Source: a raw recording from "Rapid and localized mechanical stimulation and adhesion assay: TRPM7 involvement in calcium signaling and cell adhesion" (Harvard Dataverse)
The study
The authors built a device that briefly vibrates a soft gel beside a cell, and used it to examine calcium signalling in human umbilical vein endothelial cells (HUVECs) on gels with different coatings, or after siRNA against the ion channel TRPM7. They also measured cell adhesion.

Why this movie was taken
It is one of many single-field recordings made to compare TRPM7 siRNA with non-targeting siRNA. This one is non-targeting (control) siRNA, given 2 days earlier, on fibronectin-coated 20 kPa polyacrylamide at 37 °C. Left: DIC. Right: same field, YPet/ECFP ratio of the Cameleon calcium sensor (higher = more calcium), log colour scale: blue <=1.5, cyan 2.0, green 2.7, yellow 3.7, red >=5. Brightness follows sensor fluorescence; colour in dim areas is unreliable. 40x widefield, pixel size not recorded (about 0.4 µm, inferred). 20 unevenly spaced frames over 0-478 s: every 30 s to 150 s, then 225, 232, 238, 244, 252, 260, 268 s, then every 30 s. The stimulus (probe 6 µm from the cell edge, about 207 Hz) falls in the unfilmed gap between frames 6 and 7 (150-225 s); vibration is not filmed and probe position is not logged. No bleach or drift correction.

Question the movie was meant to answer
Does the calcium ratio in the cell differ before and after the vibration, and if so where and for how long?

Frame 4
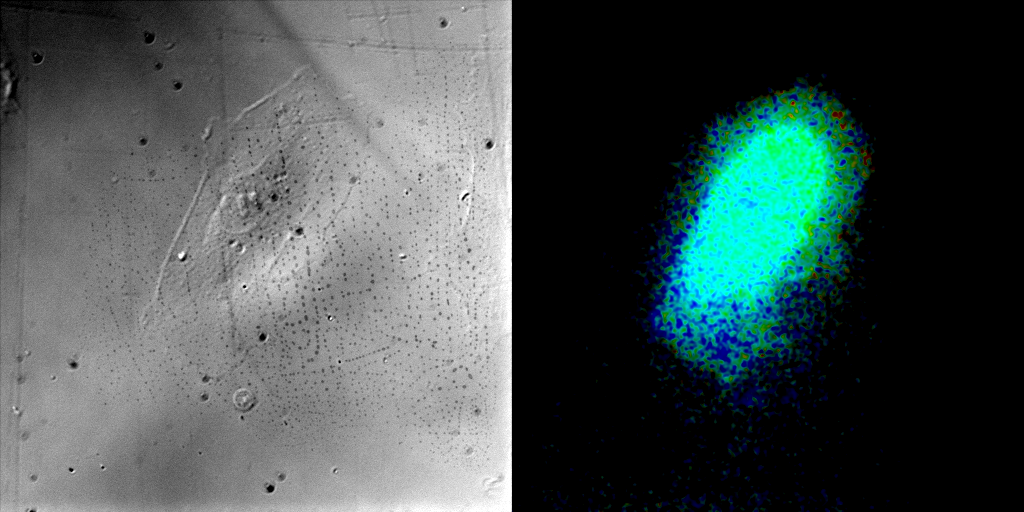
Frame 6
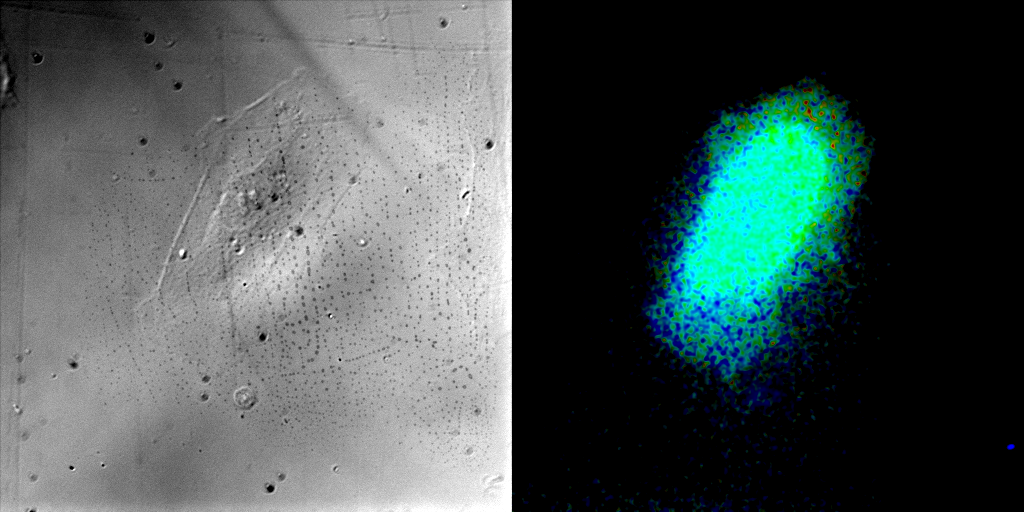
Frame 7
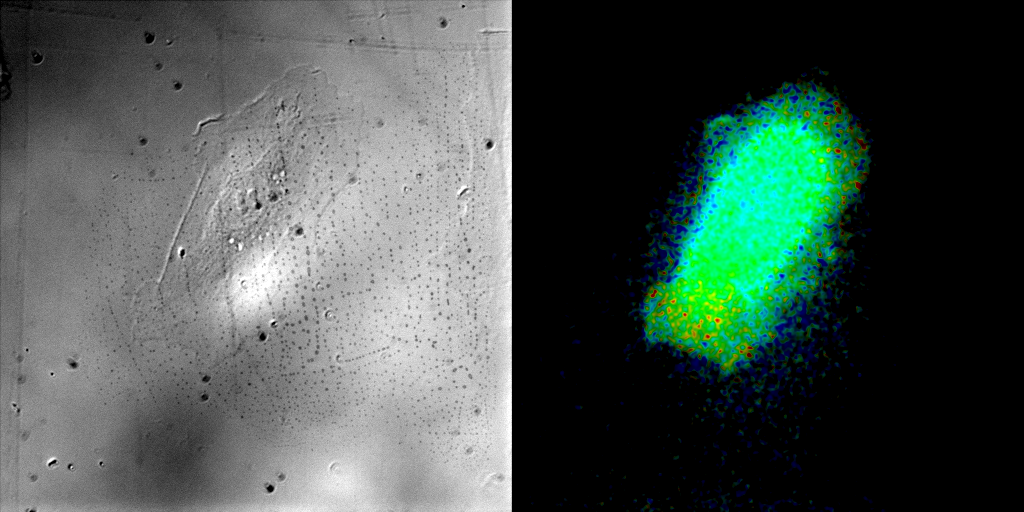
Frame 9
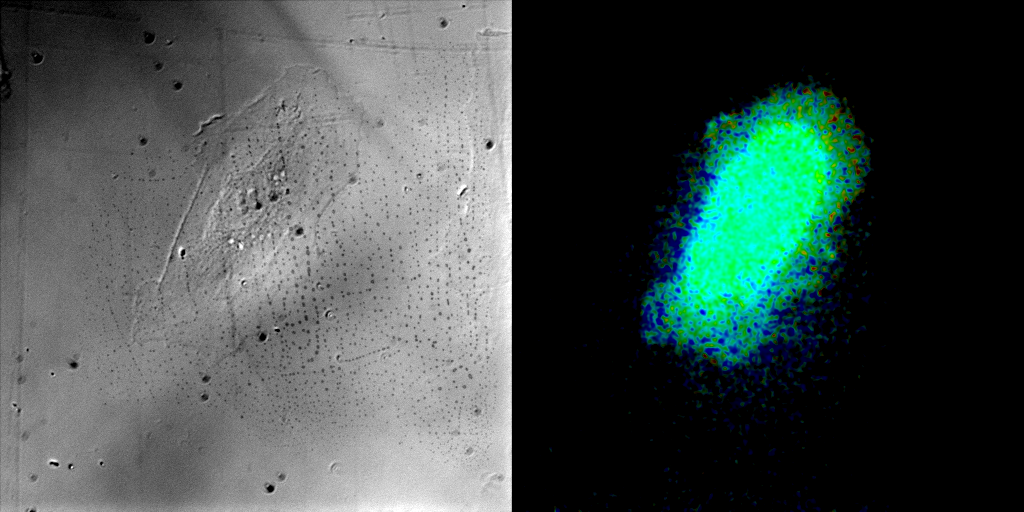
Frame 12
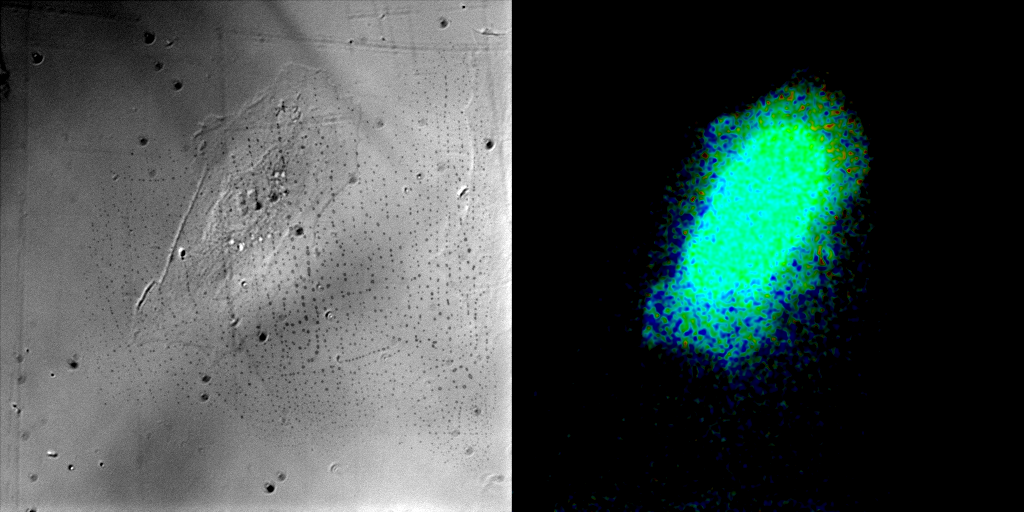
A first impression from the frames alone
Steep calcium peak at one end that collapses within seconds. Seen: in the first frame after the unfilmed vibration gap (225 s by the schedule), the Cameleon ratio is highest in the thin end lamella, about 2.8 against 1.9 before, and the thick body rises much less. By 232 s the end has lost roughly 70% of its rise, and its decay then becomes slower. Inference: brief local entry that has already stopped, followed by fast clearance in a thin sheet with much membrane per volume plus escape into the body. A local remnant of an earlier whole-cell wave would look the same, because onset and peak are unfilmed.

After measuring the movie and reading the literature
Vibrated end's calcium spike fades within seconds
In the first picture after the gel beside an endothelial cell was vibrated, the calcium signal was about 43% above rest at one thin end but only about 5% up in the far half, and 70% of that local rise was gone seven seconds later; one of five other movies showed the same kind of local, short-lived response.

When the gel beside this endothelial cell was shaken, calcium rose mainly at one end. In the first frame afterwards the Cameleon ratio at the lower-left lamella was 2.69 against 1.89 at rest; the thick body rose 8% and its far part 5%. Seven seconds later 70% of the end's rise was gone, and the rest faded more slowly. The first reader's numbers hold.

Imaging does not explain the fall. Focus and shading changed during the unfilmed gap, but frames 7 and 8 match while the ratio collapses, and equally dim lamella elsewhere stayed quiet. Opposite movement of the two colours is untested: raw channels are missing. Display saturation and widefield blur mix thin and thick parts, and the gap hides onset and peak.

The pattern appears in 2 of 6 movies, counting this one. Three others show no clear local peak, one of them too noisy to count for much, and one TRPM7 siRNA cell shows a sustained whole-cell doubling. The source paper calls the local transient typical; my sample is small.

A short local source followed by clearance, with some spread, fits best. In both responding cells the loss is fastest at the peak and slower with distance, and diffusion alone fails in both. Evidence for spread is thinner. In the sister cell calcium arrives late mainly at one ring 100-120 px away; in the main cell no ring does. An earlier whole-cell wave is therefore less likely but not excluded. Channel entry, its end and the probe's side are inferred.

Does thinness speed the decay? After matching distance and direction, the sister cell says yes (46% remaining in dim against 73% in bright parts at 40-60 px), while the main cell cannot decide. A fit that recovers a planted two-fold difference finds only 1.15 to 1.28-fold in these cells. So the reader's thin-sheet idea is possible, shown for neither cell as a mechanism, and small if real. Brightness is a poor measure of thickness.

The source paper already describes a transient rise near the probe, weaker farther away, with a time course in Fig 3. Its 2011 predecessor sorted responses into local and global, and EGTA abolished most. That supports, by inference, a need for external calcium here. By its rule this cell is a local responder. Decay by thickness was not analysed in the text read or found in searches. What remains new is only that weak hint from one of two cells. The finding is real and ordinary for this experiment.

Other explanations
1) Faster clearance in the thin lamella (the reader's idea) as a real contributor: about 40%. For: in 1 of 2 responding cells, the sister, dim pixels lose their rise faster at matched distance and direction (sideways 20-40 px: 0.37 dim, 0.50 bright; 40-60 px: 0.46, 0.73; slope dim to saturated 0.386, 0.25-0.54). Against or unresolved: in the main cell the slope has the same sign but includes zero (0.260, -0.09 to 0.57), with mixed pairs (20-40 px sideways 0.32 dim, 0.26 bright; 40-60 px 0.39, 0.51; within error). Fitted thin/thick rates differ only 1.28-fold here and 1.15-fold in the sister, although the same fit recovers a planted 2-fold difference in both. Brightness is a poor thickness proxy. 2) Remnant of an earlier whole-cell wave: about 15%. For: onset unfilmed, body a few percent up for minutes, no late arrival in the main cell. Against: upper body flat for 7 s (remaining 0.96), smooth gradient, and late arrival in the sister only. 3) Local store release or transient membrane leak instead of channel entry: about 15%, not separable here; the 2011 paper's EGTA result favours dependence on external calcium, which a leak would share. 4) Focus, shading or dim-pixel artefact: under 5% for the fall. 5) Sensor non-linearity steepening the peak's fall: possible, uncalibrated.

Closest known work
PMC4422584 (opened): nearest, same dataset; reports the local transient near the probe as typical; decay in thin against thick regions not quantified in the text read. PMC3203865 (opened in passages): same cell type, sensor and gel stiffness with an earlier probe; 80% global and 20% local responses, time courses close, middle and far, EGTA/Gd3+/streptomycin/thapsigargin tests; horizontal vibration, probe 13 um away. PMC4205119 (opened in passages): smaller bipolar-cell terminals give larger, faster calcium transients; same volume principle in another cell. PMC4337650 (abstract only): force-induced calcium in stem cells. Left as new: only a possible thickness effect on decay, suggested in 1 of 2 responding cells; not found in print for this assay.

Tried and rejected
Focus change as cause of the fall: rejected, frames 7-8 match in DIC. Dim-pixel bias: rejected, equally dim lamella elsewhere quiet. Diffusion alone: rejected by fits in 2 of 2. My first report's statement that thin and thick decay alike, so distance explains most of the contrast: withdrawn; distance-and-direction matching finds a thin effect in the sister and is inconclusive here. My first report's claim of late-arriving calcium over a wide range: narrowed to 1 of 2 cells and mainly one ring. Locating the probe from DIC shading: not possible. Raw YPet/ECFP recovery: not possible.

